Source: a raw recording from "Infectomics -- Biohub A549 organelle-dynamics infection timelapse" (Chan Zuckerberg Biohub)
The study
The archive films live human lung adenocarcinoma A549 cells carrying fluorescent organelle reporters, over time, on a combined label-free and light-sheet microscope, with and without flavivirus. With this marker there are 30 Zika virus fields (MOI 5; wells A3, A4, B2, B3, B4) and 6 uninfected fields (well A2).

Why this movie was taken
It is one of many fields recorded in the same way to follow organelles and cell state during infection; nobody chose it for what it shows. It is a Zika virus field, MOI 5, well A4. Left panel: fluorescence, green = TOMM20 (mitochondria), magenta = pAL17 (viral infection reporter). From general knowledge, not the record, such sensors are anchored in the endoplasmic reticulum and move into the nucleus once cut by the viral protease. Right panel: label-free phase of the same field, one plane. 61 frames, 30 min apart, 5 to 35 h after infection (taking the archive's 'hours post perturbation' as the first frame); 0.227 µm per pixel. Fluorescence is a projection that may not span the cells' whole depth, shown with gamma 0.7 and fixed contrast; the brightest parts can saturate. Bleaching, drift and focus are uncorrected.

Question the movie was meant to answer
Do the mitochondria, the reporter's location and brightness, and the cells' shape and number change over this period, and if so when and in which cells?

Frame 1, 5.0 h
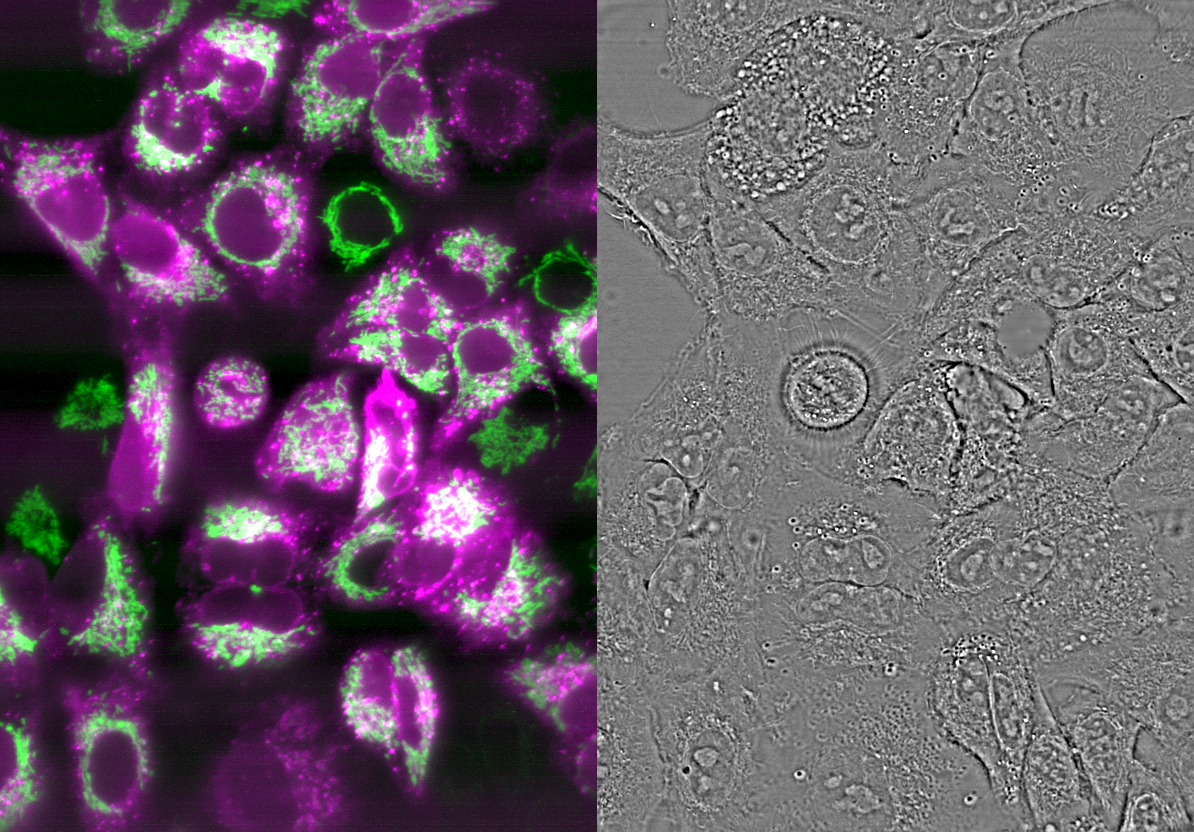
These A549 cells form a patchy epithelial layer, still adherent, metabolically active and proliferating. TOMM20, part of the import gateway in the mitochondrial outer membrane, outlines short tubules and threads gathered around the nuclei, a network that fusion, fission and microtubule transport normally keep remodelling. Zika enters by endocytosis and replicates on remodelled ER membranes, where its NS2B-NS3 protease cuts the viral polyprotein. If pAL17 works like similar ER-anchored sensors (PMC9640912), that protease should also release it into the nucleus, so the experiment tests when each cell makes active protease and what happens to its mitochondria and survival.

At 5 h most cells look intact, with no widespread rounding or mitochondrial collapse. pAL17 is mainly cytoplasmic and punctate, but a few cells on the left already have diffusely filled nuclei. Uninfected fields hold similar nuclei at this hour, so baseline leakage is likelier than early cleavage. Expression is uneven: some cells show TOMM20 with little or no pAL17, so their infection could go unreported. One rounded cell held by retraction fibres, its mitochondria dispersed, is probably in mitosis, and two cells with facing nuclei and mitochondria at opposite ends may be sisters. A narrow, very bright pAL17 cell and a granule-filled pair near the top may be stressed, though infection need not be the cause.

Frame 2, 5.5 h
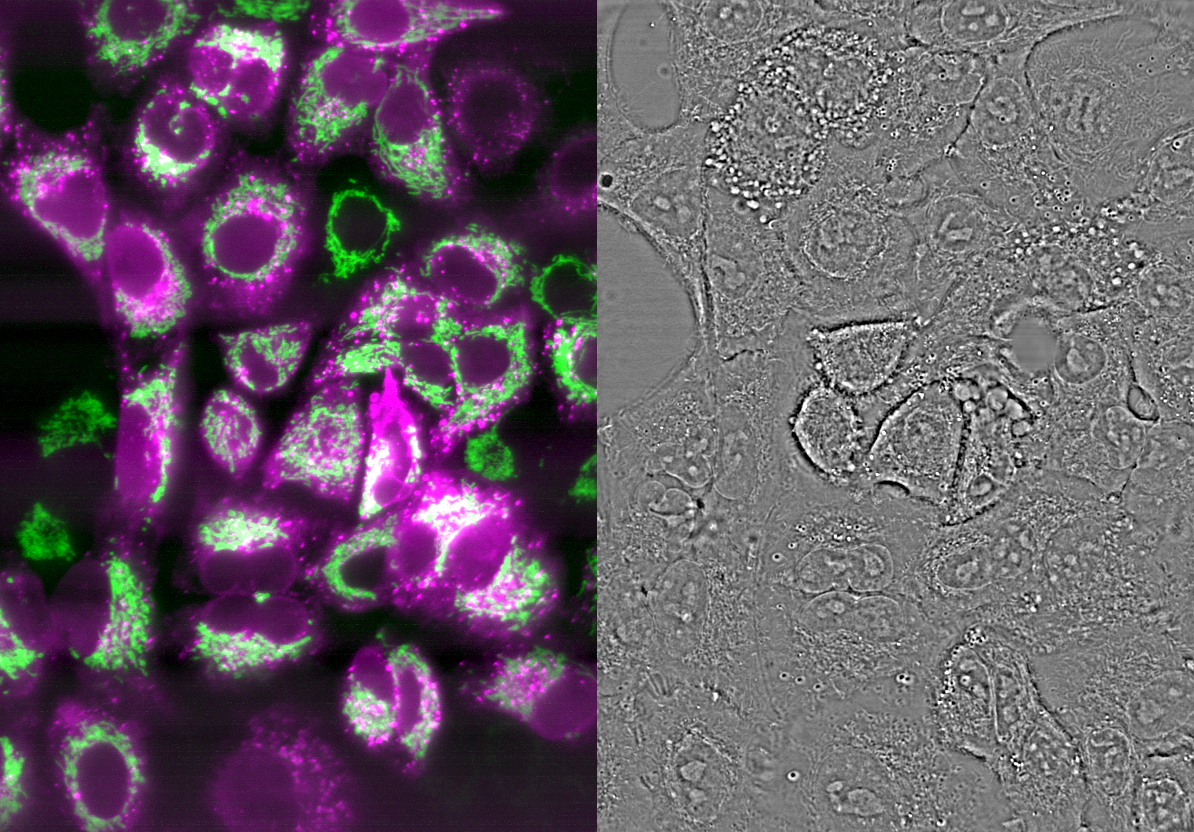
The rounded cell held by retraction fibres has divided, which confirms mitosis: two smaller cells now sit where it was, so cytokinesis finished, or nearly so, within 30 minutes. Its scattered mitochondria were shared between both daughters, and TOMM20 already shows short threads in each. The upper daughter has flattened into a cornered shape, with its mitochondria bordering a re-formed nucleus, while the lower one is still compact, so re-adhesion is uneven. At least this cell could still cycle, whether or not it is infected.

The narrow cell with very bright pAL17 is getting worse. Round blisters have appeared at its upper end in phase, and pAL17 outlines small blebs there. Blebbing probably reflects membrane detaching from a contracting cortex, as in early cell death, but reporter overload or pre-existing damage is as plausible as infection at this hour.

Elsewhere mitochondria stay threadlike and merely rearrange. The left-hand cells keep their filled nuclei and no clear new wave of nuclear pAL17 appears, so widespread protease activity is not yet evident.

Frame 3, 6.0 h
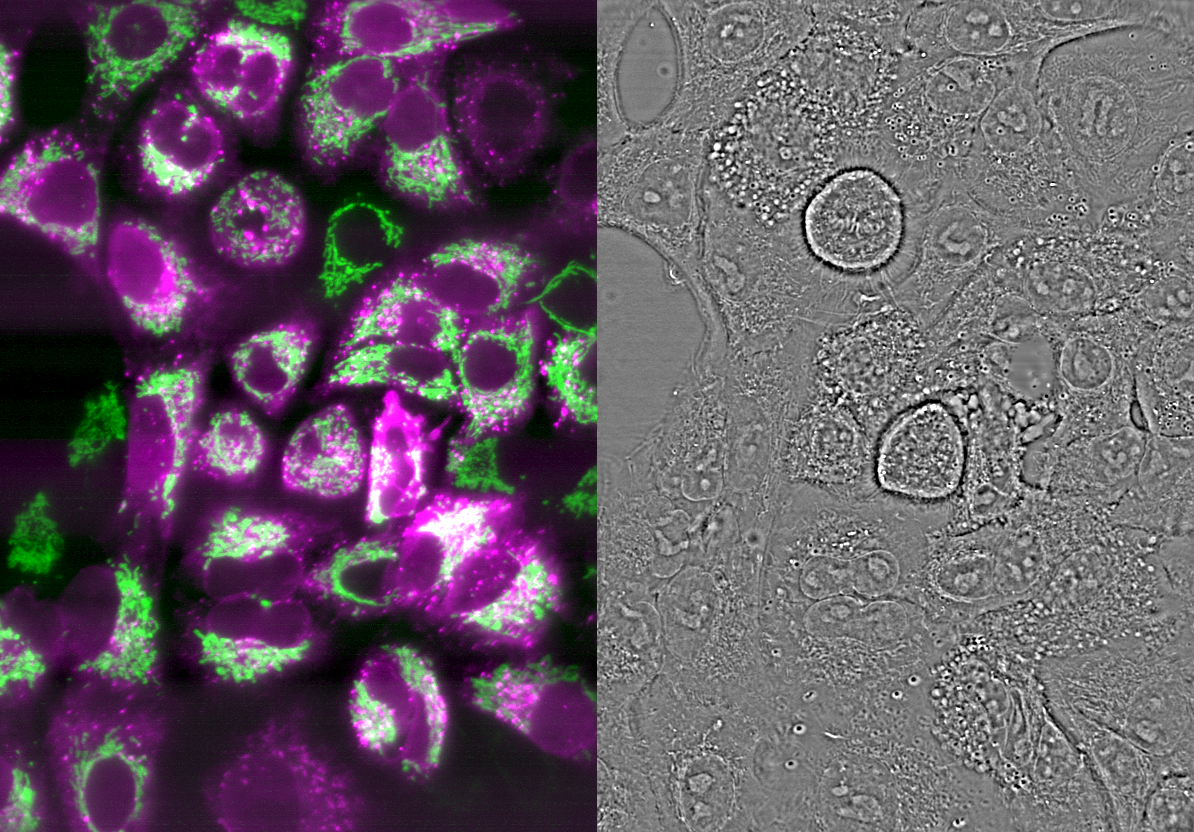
Another cell has entered mitosis, so cycling continues at 6 h. The flat cell below the granule-filled pair, which had a large intact nucleus, has become a sphere within 30 minutes. Its perinuclear mitochondria are now scattered in short pieces around a central zone that excludes both markers, where phase shows dense bars, probably condensed chromosomes. Mitotic fission probably fragments the network; nuclear envelope breakdown would also mix pAL17 pools, making its location unreadable as a protease signal for now.

The triangular cell beside the blebbing one has also retracted and rounded, with dispersed mitochondria. Mitosis is likely, but no chromosomes are clear, so detachment under stress remains possible.

Both earlier daughters have lost their steep phase edges, so they are spreading again, with mitochondria gathering around their nuclei. The bright pAL17 cell extends more blebs along its side but keeps its mitochondria and attachment; it has not visibly lysed. No new cells show clear nuclear pAL17 accumulation.

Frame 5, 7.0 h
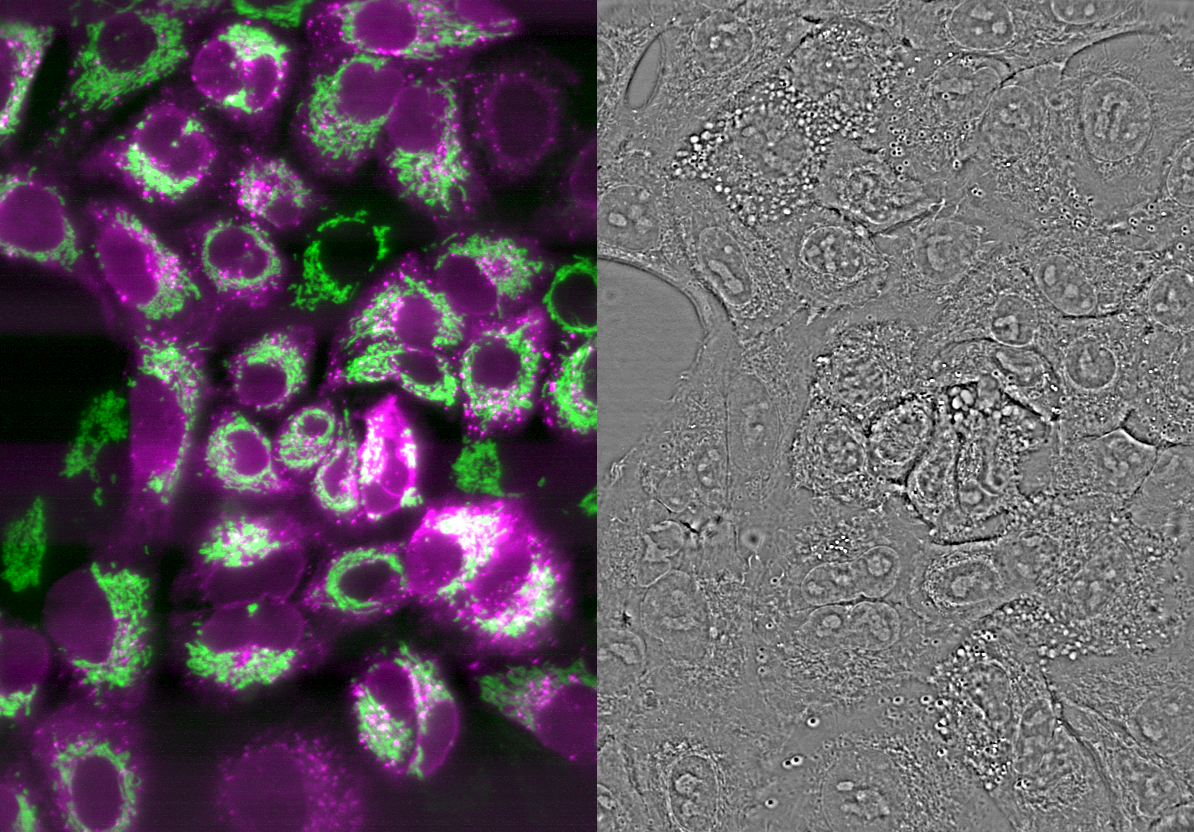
Both rounded cells have completed mitosis, so the triangular one was dividing rather than detaching under stress. By 6.5 h each was replaced by two daughters, and by 7 h these have lost most of their spherical shape and are spreading. Re-formed nuclei now exclude TOMM20, while the scattered mitochondrial pieces have become perinuclear rings and short threads. Fusion and renewed microtubule transport probably rebuild these networks as the daughters enter G1. In the upper division, one daughter holds most of the bright pAL17 puncta, so reporter level can differ between sisters without any difference in infection.

The very bright pAL17 cell has not lysed: its side blebs have largely withdrawn and its body has broadened, although blisters persist at its upper end. That weakens my earlier impression of steady decline toward death.

Elsewhere mitochondria remain threadlike. Diffuse pAL17 in new nuclei could reflect mixing during mitosis, and no other cell shows a clear nuclear rise, so protease onset is still not evident.

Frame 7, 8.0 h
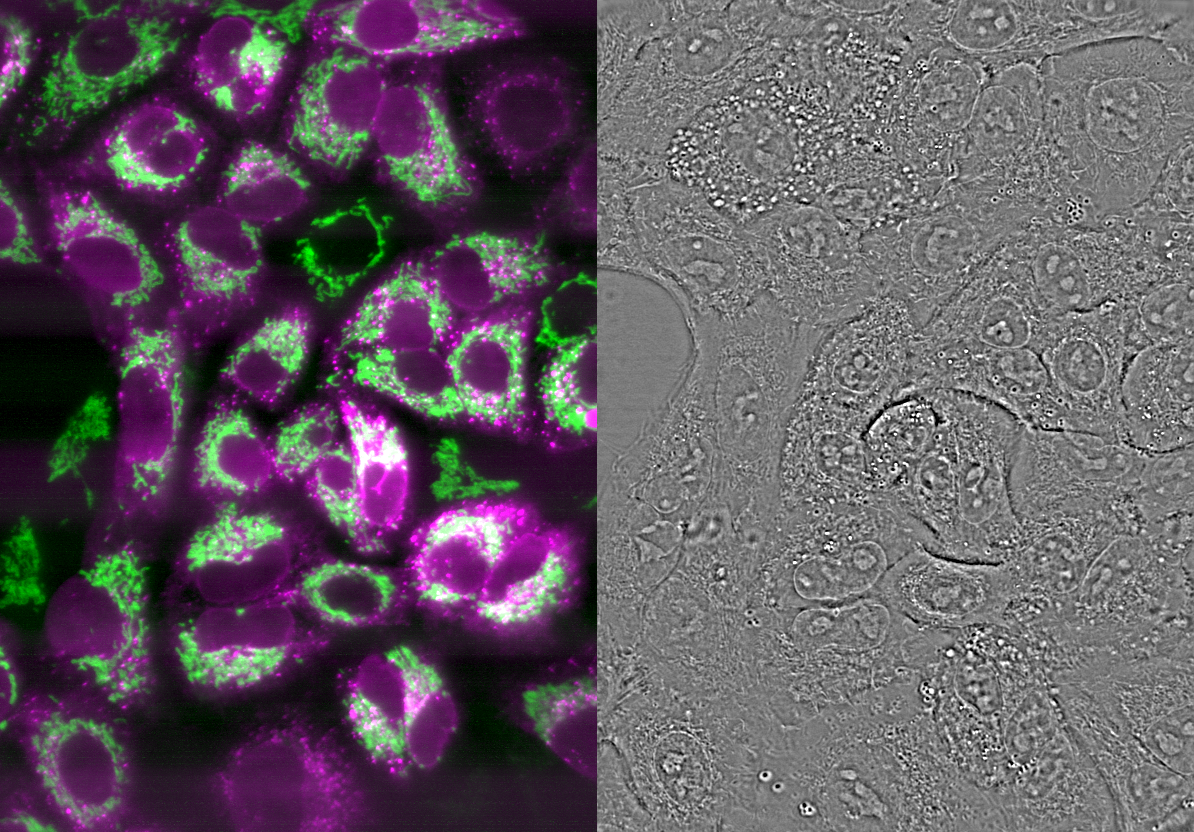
The four new daughters are settling into early interphase, and no further cell rounds up. In phase their steep edges have faded and nucleoli are visible, although the pair beside the bright pAL17 cell still sits against a raised border. TOMM20 has loosened from tight rings into threads and caps on one side of each nucleus. In the upper pair the nuclei now face each other with mitochondria on the outer sides, which supports reading the older facing-nuclei pair as sisters. Microtubules regrowing from each centrosome probably set this polarity.

The bright pAL17 cell has lost its blisters by 8 h. Its nucleus occupies the lower end, indented by reporter-rich cytoplasm, with mitochondria packed above. Blebbing was therefore reversible, probably a passing cortical contraction, which argues against my early-death reading.

The strongly expressing pair has drawn in, and pAL17 puncta crowd its upper margin. That could be ER or vesicle clustering, or reporter aggregation. No nucleus clearly gains pAL17, so protease onset remains unproven.

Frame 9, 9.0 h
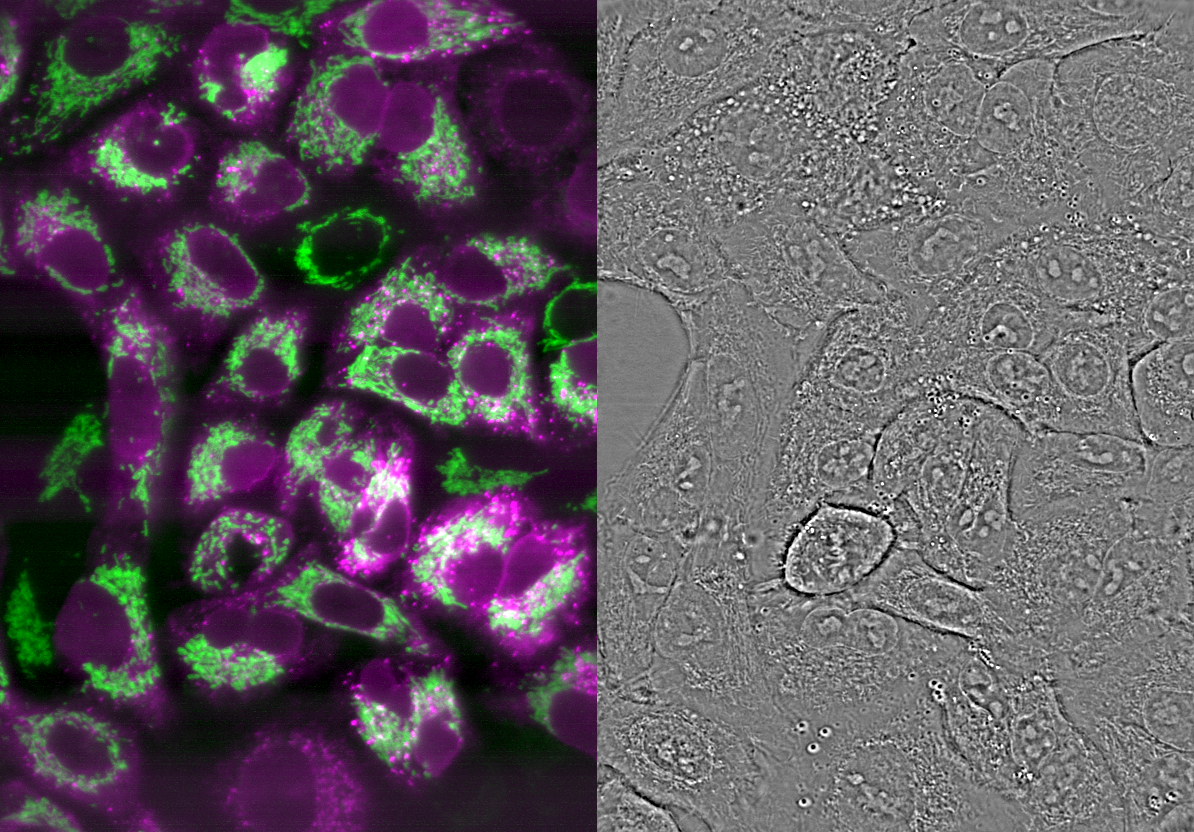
Another cell has entered mitosis: the upper member of the facing-nuclei pair was still flat at 8.5 h and is a sphere on retraction fibres by 9 h. Its mitochondrial cap has broken into short, scattered pieces, and phase shows dense central bars, probably condensed chromosomes in the zone that excludes TOMM20. Its partner stays flat and in interphase, with a lobed or possibly double nucleus. Such cells usually cycle for about a day, so the two were probably not newborn at 5 h; they may be older sisters or simply neighbours.

The bright pAL17 cell keeps recovering: its raised border has softened, and mitochondria and reporter puncta now lie at both ends of its nucleus. pAL17 marks the nuclear rim more strongly than its interior, as expected for intact reporter in the ER and the continuous nuclear envelope. The strongly expressing pair has spread again. No interphase nucleus clearly fills, so protease onset is still unproven.

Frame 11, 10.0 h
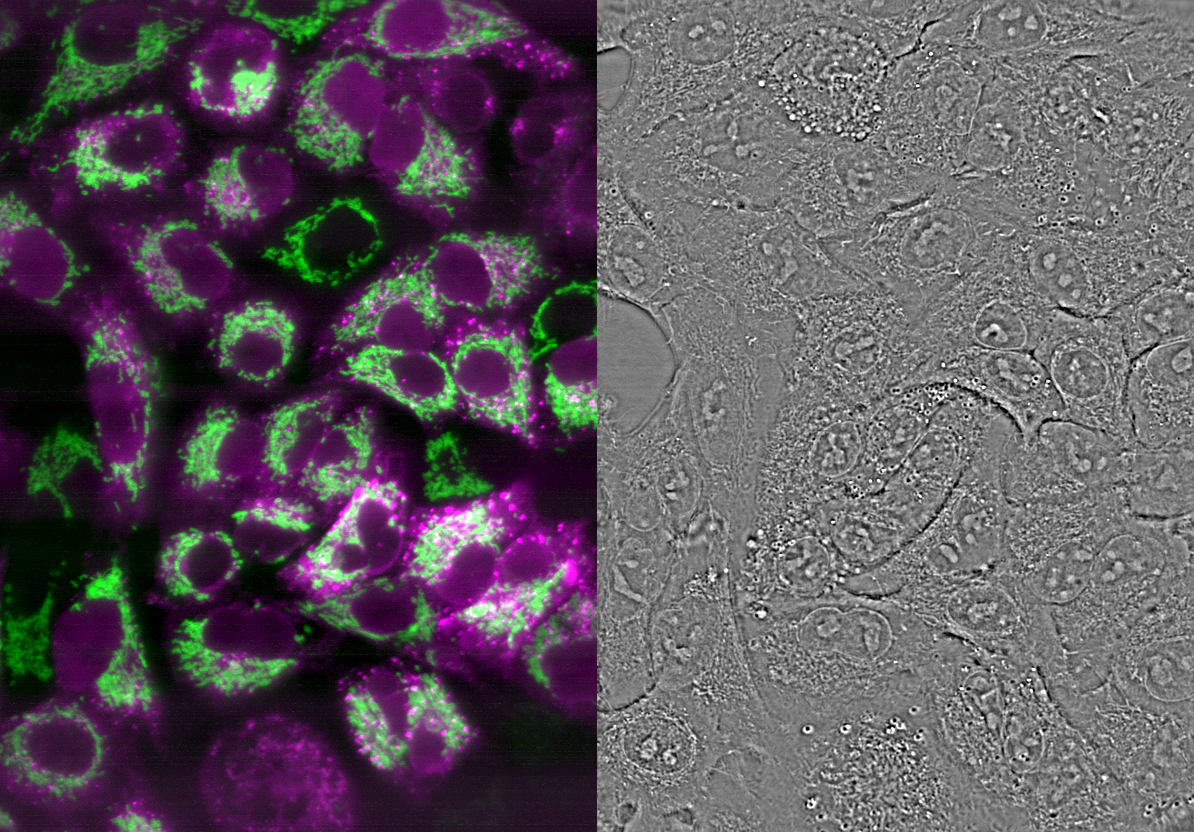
The layer is still proliferating at 10 h. The rounded member of the facing-nuclei pair divided by 9.5 h, and by 10 h its daughters are flattening, their mitochondria drawn from scattered pieces into a perinuclear ring in one and a one-sided cap in the other. A cell near the top right, with faint pAL17 and little visible TOMM20, was flat at 9 h, a sphere on retraction fibres at 9.5 h and two spreading cells at 10 h. Mitotic passage therefore remains fast.

The lower cell with pAL17 but almost no TOMM20 has changed sharply: its smooth nucleus no longer stands out, pAL17 is mottled across a rounder body, and phase is coarsely granular. Early mitosis with envelope breakdown is likely, but injury is possible.

The upper granule-filled cell has contracted, concentrating its granules around clumped mitochondria, which suggests stress without proving infection. The very bright pAL17 cell has broadened further, its mitochondria spread beside a notched nucleus. One previously dark nucleus in the upper-right group brightens by about a third between 9 and 10 h without dividing. That could be the first reporter cleavage, but the step is small and must persist to count.

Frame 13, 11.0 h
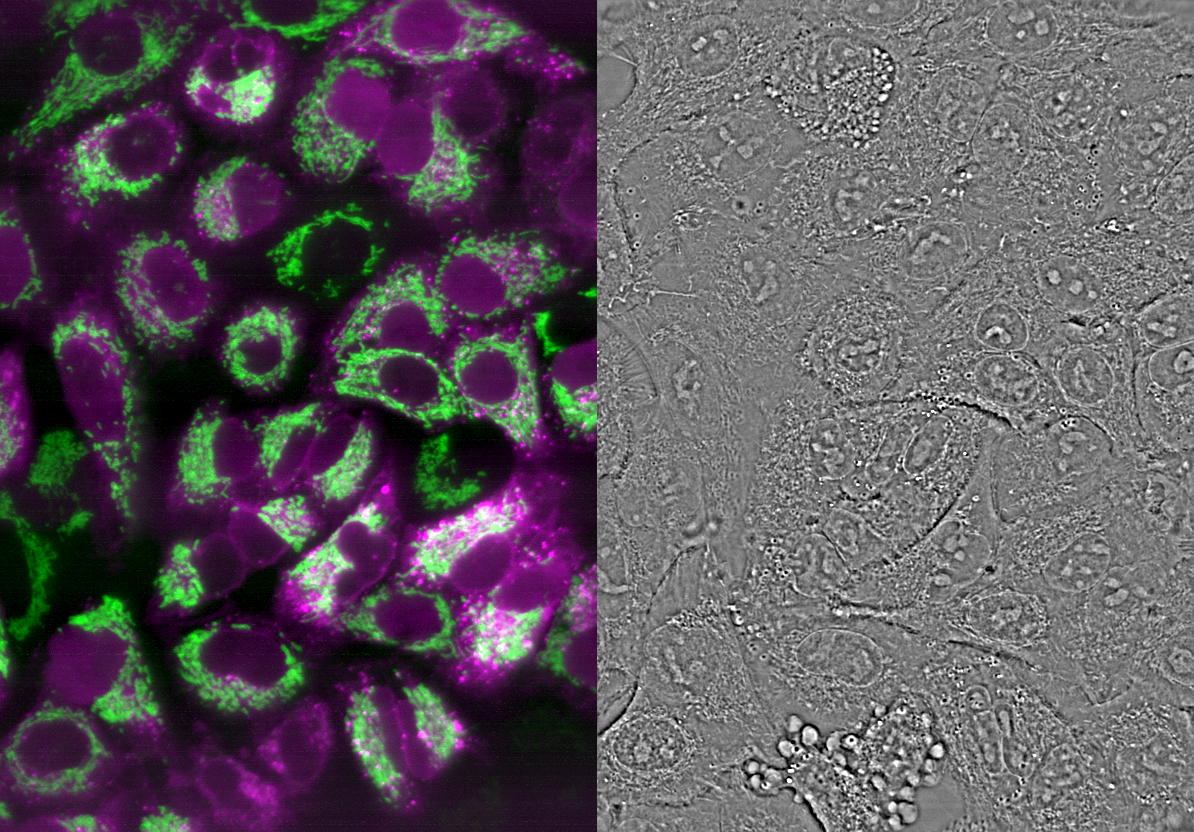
PAL17 is now entering interphase nuclei. One of two touching upper cells brightens evenly across its nucleus from 10 to 11 h, until it outshines its own cytoplasm, and the previously dark nucleus in the upper-right group has risen by about three quarters since 9 h. Neither cell divided, so mitotic mixing cannot explain the change, and bleaching would lower the signal. Protease release of the reporter is the best reading, so viral protease probably becomes active in the first cells at about 10 to 11 h.

The dividing layer is also spreading to cover bare substrate: the cell-free gaps on the left nearly close as cells shift toward them and a pAL17-positive cell extends in from the edge. Actin-driven lamellae probably power this.

The lower cell with almost no TOMM20 becomes a compact sphere at 10.5 h. By 11 h pAL17 shows two bodies while phase shows large blebs around a granular mass. Mitosis with strong cortical blebbing as the daughters re-spread fits best, but apoptotic fragmentation would look similar; whether both bodies flatten will decide. The upper granule-filled cell stays contracted, its mitochondria compacted to one side, so its stress persists.

